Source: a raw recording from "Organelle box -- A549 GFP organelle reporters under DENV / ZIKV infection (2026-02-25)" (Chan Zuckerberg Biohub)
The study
Live A549 human lung adenocarcinoma cells, each well carrying one GFP-tagged organelle marker, were imaged in 3D every 6 h on a spinning-disk confocal in two uninfected wells, a Dengue-virus well and a Zika-virus well. The collection allows organelles and cell state to be compared between conditions.

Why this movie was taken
It is one of 9 Dengue fields (well C3) with this marker; 8 Zika and 17 uninfected fields share its layout, scale and contrast. Nobody chose it for what it shows. Left: GFP-tagged NCLN, an endoplasmic reticulum marker, as a maximum projection that may not span the whole cell depth (gamma 0.7; brightest parts can saturate). Right: label-free phase of the same field, one plane, reconstructed from brightfield. Four frames, at 0, 6, 12 and 18 h after the first; 0.352 µm per pixel. Filming began a few hours after virus was added; exact delay and dose are not given. No channel reports which cells are infected. Cells can move, divide or detach unseen between frames. Bleaching, drift and focus are uncorrected, and fields of one well may overlap and are not independent replicates.

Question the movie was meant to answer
Do the distribution and brightness of the ER marker, and the shape, number and condition of the cells, change over 18 h in a well given Dengue virus, and does any change differ from uninfected wells?

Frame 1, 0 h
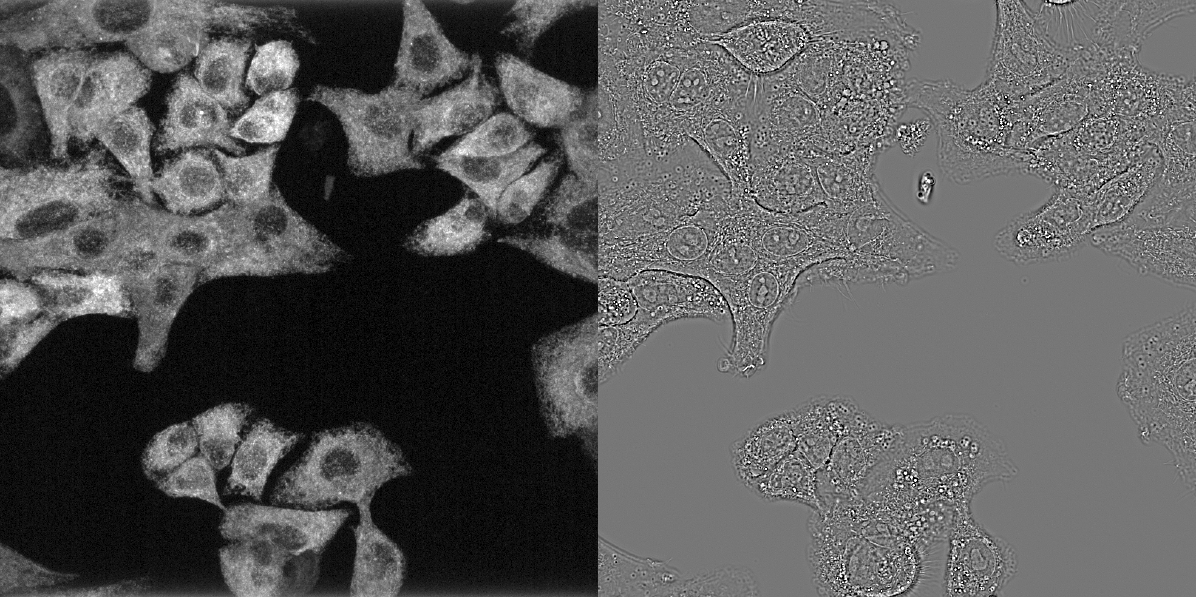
These A549 lung epithelial cells carry GFP on NCLN (nicalin), an ER membrane protein known from other work to belong to a translocon-associated complex that helps make multi-spanning membrane proteins [PMC7505659]. Dengue depends on this same organelle: its RNA is translated at the ER into a membrane-threaded polyprotein, its replication compartments invaginate into the ER, and virions assemble there [PMC8041242]. The experiment asks whether that use visibly reorganises the ER or harms the cells over 18 h.

At this first time point, a few hours after virus was added, the ER looks continuous and ordinary. NCLN fills the cytoplasm as a fine mesh, outlines several nuclei, thins into separate strands at some cell edges, and is weak over the nuclei. Compact cells are brighter than spread ones, probably because they are thicker, though expression may also differ. In one broad, flat area, several nuclei share ER without clear boundaries, so it may be a multinucleate cell or closely apposed, overlapping cells.

The cells form adherent islands with free space around them. A few cells are already rounding: one in the upper island and others at the field's edges draw in and leave retraction fibres. The upper one shows no clear nuclear outline, which fits entry into mitosis but does not prove it. Two small, coarse, NCLN-poor bodies in the free space are probably older debris. Most other cells show clear nucleoli and many granules or droplets. Infection cannot be assigned to any cell, so this is a starting reference and not an uninfected baseline.

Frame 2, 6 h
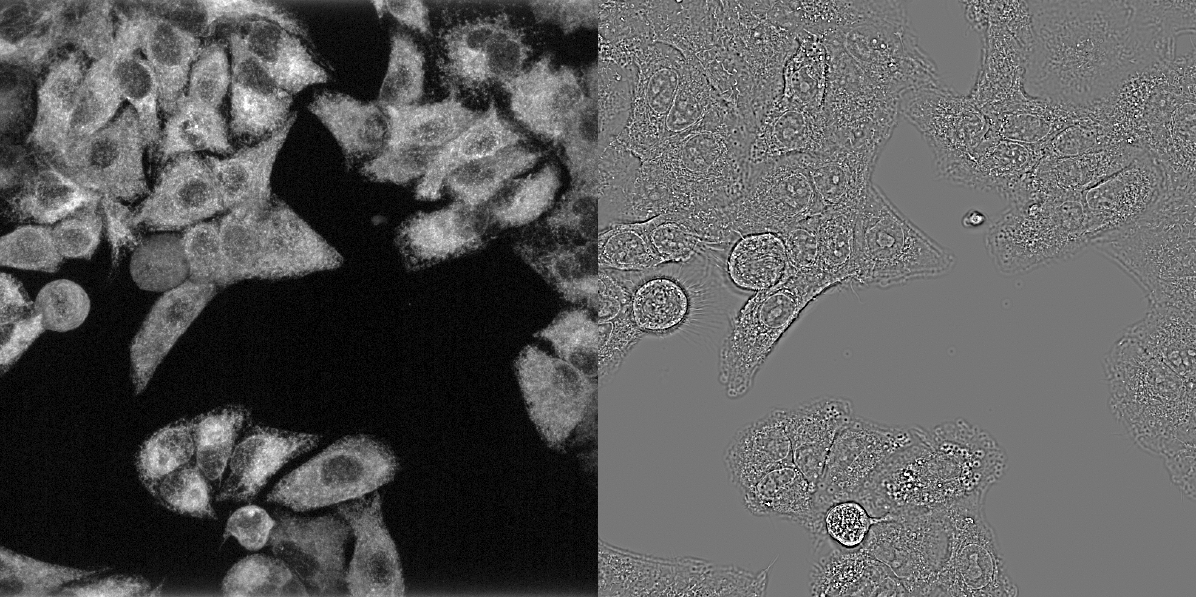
The cells have rearranged extensively in 6 h, and the ER has begun to gather beside the nucleus in some of them. This is clearest in the compact cluster of the lower island, where NCLN was fairly even at 0 h: regions standing well above the local average (over 1.7 times) grow from about 1% to 12% of the cluster's area. Flaviviruses, Dengue included, are known to concentrate ER in perinuclear replication compartments [PMC10754076], but juxtanuclear ER also occurs in uninfected cells of this collection, so the cause is open.

The broad area that seemed to share ER has resolved into separate cells, one now an elongated spindle, so it was probably mostly closely apposed cells rather than one multinucleate cell. Two large, smooth spheres now sit at this island's edge. One has fine retraction fibres around it in phase and NCLN surrounding a dim, mottled centre, which fits mitotic rounding, when the ER is pushed outward from the chromosomes. The other has dim, even NCLN, and its state is unclear. A smaller, tethered sphere in the lower island, about 16 µm across, has a bright NCLN rim and coarse phase texture; it could be dividing or dying.

Cells were already rounding at 0 h, and rounding also occurs in uninfected fields, so it cannot be attributed to Dengue.

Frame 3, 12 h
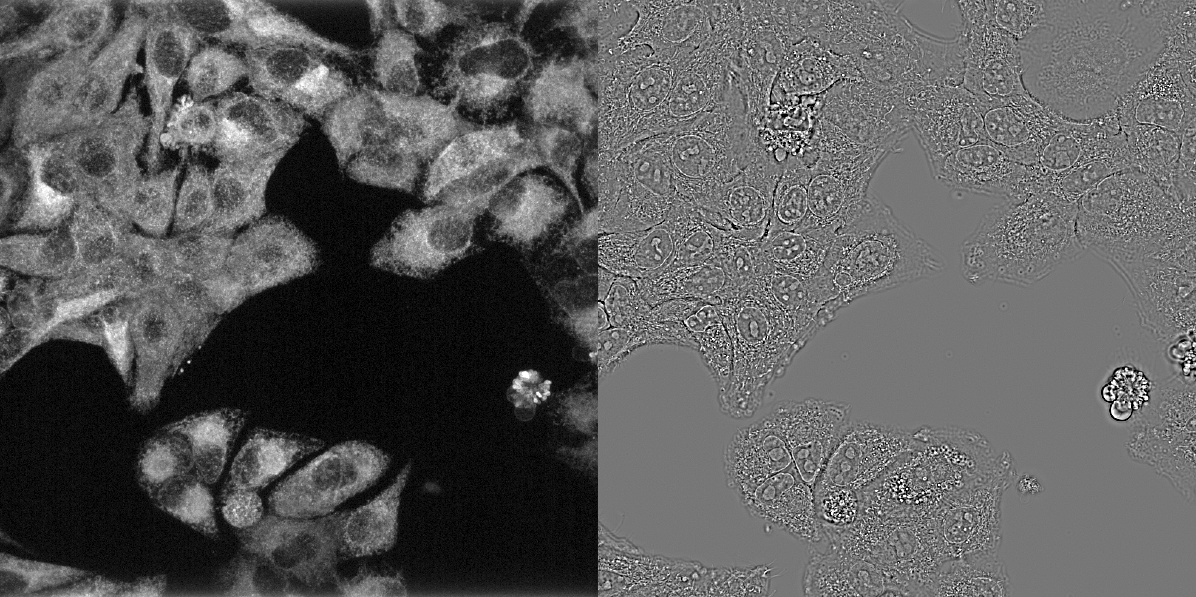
Blebbing cell death is now visible, while most of the layer stays attached. In the upper island, one cell is breaking into NCLN-bearing blebs around a shrunken body with coarse phase texture. A lobed, rounded body with very bright NCLN in its small blebs lies near the right-hand cells, where a bright pair is no longer seen, and a second blebbing body sits just above it at the field's edge. Blebbing fits apoptosis, in which actomyosin contraction breaks up the cell and carries ER into the blebs, but no death marker confirms it. Four uninfected fields from two wells show no comparable new bleb cluster, although one already held a lobed, blebbing body at 0 h, so some death is background.

The two large spheres are gone and flat cells fill their area, compatible with division and respreading, though neither was seen. A small sphere persists in the lower island. If it is the same cell, it has shrunk from about 16 to 13 µm and its NCLN rim has become an even speckle; 6 h of rounding favours dying over normal mitosis.

The dense juxtanuclear NCLN that appeared by 6 h persists in the lower island and is now plain in several upper-island cells. Dengue could be gathering ER membrane there, but cell thickening would look similar in projection, and uninfected cells can also hold NCLN this way.

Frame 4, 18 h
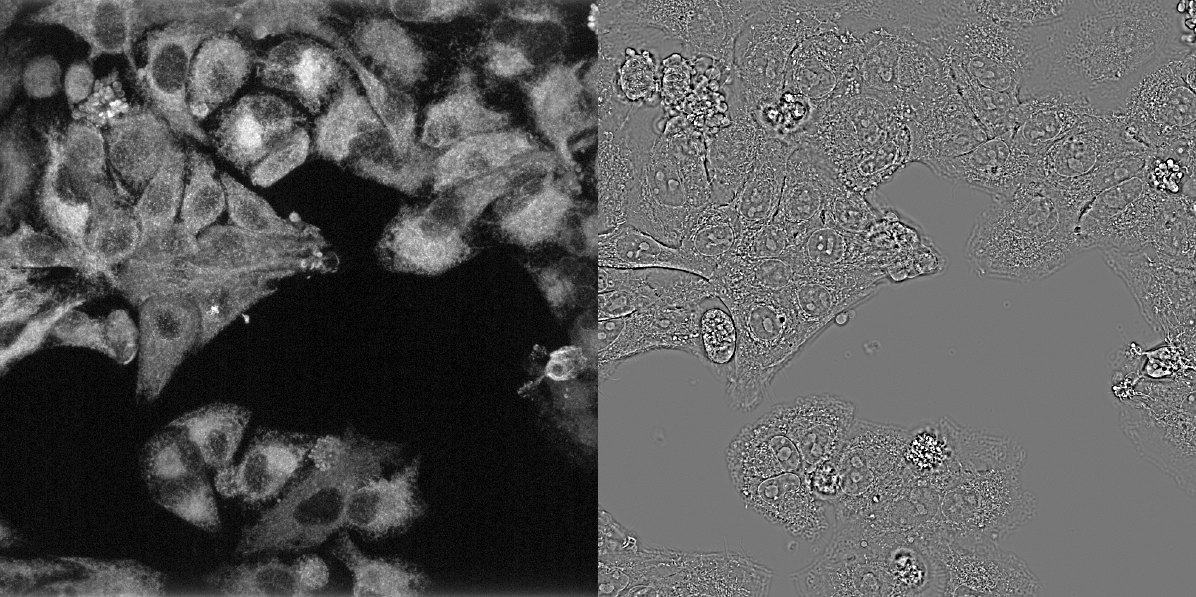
Cell death has spread, yet most A549 cells remain attached with a continuous ER mesh. In the upper island, a new cluster of NCLN-filled blebs lies beside two small rounded bodies, while the body that was blebbing at 12 h is probably the compact, NCLN-poor remnant nearby. Another coarse, lobed body has appeared within the right-hand island and one at the field's corner. Near where the detached lobed body lay there is now a contracted, tethered body with an NCLN-bright rim, a vacuole-like hollow and trailing fragments; it may be that body collapsed, or a neighbour dying. The lower island's small sphere has shrunk further, to about 10 µm, strengthening the case that it was dying, and coarse bodies have appeared near it. The smooth oval cell at the upper island's lower edge could be dividing or dying.

At that island's free tip, a thin, spread cell edge has drawn into a coarse, blebbing mass with NCLN in streaks behind it, probably from contraction and possibly the start of death.

Dense juxtanuclear NCLN persists. The lower cluster has dimmed by about a fifth since 12 h, but its signal stays nearly as concentrated, so the ER has not returned to an even mesh. Across the field, strongly concentrated ER covers about 1.5% of the cell area outside coarse bodies, against at most 0.9% in four uninfected fields. That is compatible with Dengue gathering ER, but one well and no infection marker cannot show it.

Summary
NCLN marks the ER, the membrane system on which Dengue makes its proteins, builds replication compartments and assembles virions. At 0 h, A549 cells hold a continuous ER mesh around nuclei and form attached islands, with a few cells already rounding. By 6 h they have rearranged, and lower-island cells have begun to hold dense NCLN beside the nucleus. Three new spheres stand out: one large sphere with retraction fibres fits mitosis, another is uncertain, and a smaller one in the lower island probably went on to die. By 12 h the large spheres are gone, compatible with division or with unseen movement or loss. One upper-island cell is blebbing, two blebbing bodies lie near the right-hand cells, and dense juxtanuclear NCLN has appeared in more cells. By 18 h more blebbing clusters and coarse bodies have appeared, the lower island's sphere has shrunk to about 10 µm, and the upper island's tip has contracted and blebbed. Most cells nevertheless stay attached with an ER mesh. The blebbing suggests apoptosis, with ER carried into the fragments, but neither apoptosis nor infection is directly marked.

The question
The movie answers this partly. ER distribution changes: strongly concentrated NCLN (over twice the local average, outside coarse bodies) rises from almost none to about 0.8, 1.0 and 1.5% of cell area at 6, 12 and 18 h. A second Dengue field rises to 1.9%, while four uninfected fields never exceed 0.9% and do not rise steadily after 6 h. The difference is suggestive, because uninfected cells show juxtanuclear ER too. Mean NCLN brightness falls by about 14% over 18 h, against 1 to 14% in the uninfected fields, so no brightness effect can be claimed. Cell condition worsens locally: new blebbing bodies appear at 12 and 18 h here and at 12 h in the second Dengue field, with none comparable arising in the four uninfected fields. Layer growth is also weaker: NCLN-covered area rises from 56 to 65% here and 42 to 47% in the second Dengue field, but 1.4- to 1.6-fold in the uninfected ones. Cell number itself was not counted, because cells overlap and move unseen. So death, spreading and ER gathering lean away from uninfected wells, but only one Dengue well was compared, its fields are not independent, and attributing this to infection needs a marker.

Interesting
1. Neighbouring lower-island cells show dense juxtanuclear NCLN together from 6 h. They could be related cells, locally infected cells, or cells thickening under crowding. Dengue and Zika are known to gather ER into perinuclear replication compartments, which for Zika increase rapidly from about 16 h after infection [PMC10754076]. The pattern is clear, the cause is not. Optical sections with staining for viral double-stranded RNA or NS3 would separate ER gathering from thickness.

2. A lower-island cell is packed with coarse droplets or vacuoles in phase from 0 to 12 h, and a compact, coarse body occupies nearly the same place at 18 h. Droplet loading may precede death, but identity across 6 h gaps is uncertain and droplet-rich cells are common in uninfected fields, so confidence is low. Imaging every 10 minutes with lipid-droplet, lysosome and caspase reporters would test this.

3. The small sphere among living lower-island cells shrinks from about 16 to 10 µm between 6 and 18 h, and upper-island death recurs near the earlier blebbing cell. Neighbours might engulf dying cells, or share a local stress or infection. Confidence is low. Membrane-labelled 3D imaging would reveal engulfment, and spatial statistics against uninfected fields would test clustering.

